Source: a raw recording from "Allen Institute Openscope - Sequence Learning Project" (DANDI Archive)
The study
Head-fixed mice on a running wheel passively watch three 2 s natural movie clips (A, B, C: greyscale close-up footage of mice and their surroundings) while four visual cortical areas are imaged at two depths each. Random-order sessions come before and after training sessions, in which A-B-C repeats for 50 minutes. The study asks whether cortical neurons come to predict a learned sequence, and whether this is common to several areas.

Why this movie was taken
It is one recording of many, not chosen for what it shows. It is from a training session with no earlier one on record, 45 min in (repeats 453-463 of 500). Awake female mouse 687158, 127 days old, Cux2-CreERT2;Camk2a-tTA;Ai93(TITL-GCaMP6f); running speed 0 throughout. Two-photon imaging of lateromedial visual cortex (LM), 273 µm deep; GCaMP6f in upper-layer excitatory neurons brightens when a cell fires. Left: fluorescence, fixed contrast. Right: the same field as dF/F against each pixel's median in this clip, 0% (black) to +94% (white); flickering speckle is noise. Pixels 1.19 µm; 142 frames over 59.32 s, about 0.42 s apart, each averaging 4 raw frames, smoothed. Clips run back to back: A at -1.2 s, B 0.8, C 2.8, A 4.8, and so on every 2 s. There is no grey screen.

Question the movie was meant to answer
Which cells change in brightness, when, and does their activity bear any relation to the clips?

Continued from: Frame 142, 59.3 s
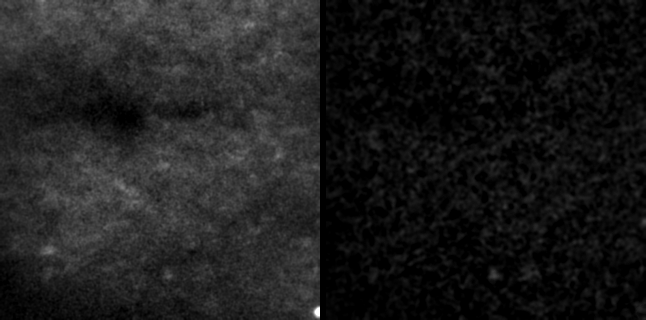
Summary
This patch of LM works by sparse, shifting firing. Upper-layer excitatory neurons share input and are probably kept mostly silent by unlabelled inhibitory cells, so a few fire at once and others soon replace them. Calcium entering with spikes brightens GCaMP6f, and the signal fades as calcium is cleared, often within about 0.4-0.8 s. At 0.0 s a lower-left soma dominates; by 24.4 s a different set is active. Activity is densest from about 23 to 42 s, then falls sharply. Some neurons fire far longer. The extreme bottom-right cell bursts in six successive Bs (26.1, 31.1, 37.9, 44.2, 49.6-50.1 and 56.0 s), most with fine dendrites lit, and its soma stays about twice as bright after the first burst. An upper-right neuron bursts at 26.5 s, then from 30.3 s stays strongly active for about 12 s, relighting processes near 32.4, 35.3, 38.3-39.1 and 40.4 s. It is near its median by about 43.8 s. Neuropil, probably reflecting shared input, tends to peak early in clip A and dim late in it.

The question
Partly answered. Which cells change, and when, is clear, and some of their timing does relate to the clips. A bottom-centre neuron is raised 1.5-1.9 s into six of ten Cs (4.6, 16.4, 22.7, 46.7, 52.6 and 58.5 s), and sometimes late in A. Its left neighbour fires 0.8-1.1 s into five of ten Bs (about 1.7, 7.6, 13.9, 19.8 and 56.0 s). A left-edge neuron fires clearly in four Cs (9.7, 15.6, 21.5 and 57.2 s) and faintly in two, but also in one A (11.4 s). The bottom-right cell's B bursts begin from just before B to 1.3 s into it, with one burst around a C-to-A switch. Among 31 sites active in at least three cycles, 12 recur at one point in the cycle more than randomly shifted cycles would (p < 0.05), where one or two are expected; some sites overlap, so the exact count is uncertain. In another training clip from this mouse four days later, cells at the first three positions again fire mainly in C, B and C respectively, on only some repeats. Sparse episodes fixed in time but variable in strength are known from V1 during repeated natural movies (PMC8397750). Prediction cannot be judged: fixed order makes late drive from one clip look like anticipation of the next.

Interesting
First, the upper-right neuron's long episode contains repeated dendrite-lit bursts about 2-3 s apart, in all three clips. This could be intrinsic bursting or a state-dependent excitable period. Abnormal activity linked to indicator expression is less likely: such events were found as field-wide signals, in one of seven mice of this genotype (PMC5604087), whereas this is one cell. I am fairly sure of the episode, unsure of its cause. Electrical recording from such a cell, or checking its whole session, would help.

Second, dendrites dim before somata at 32.4-33.2 s. Faster calcium clearance in thin processes is likely, but somatic saturation and movement in depth could mislead. Faster imaging at lower gain, with soma and dendrites in focus, would test it.

Third, neuropil follows the 6 s cycle more than randomly shifted cycles would (p about 0.006), falling late in most As, though not in the A at 52.9 s. The late-A low recurs in this mouse's later training clip, and in a random-order clip neuropil also falls during A and is low on grey screens. That favours visual drive over sequence position. In V1, neuropil responses are more reliable than those of neighbouring cells (PMC5519560). My confidence is moderate: each clip is one minute, and focus could contribute. Averaging all 500 repeats, with pupil and depth-motion records, then comparing random-order sessions, would separate clip drive from arousal or sequence position.

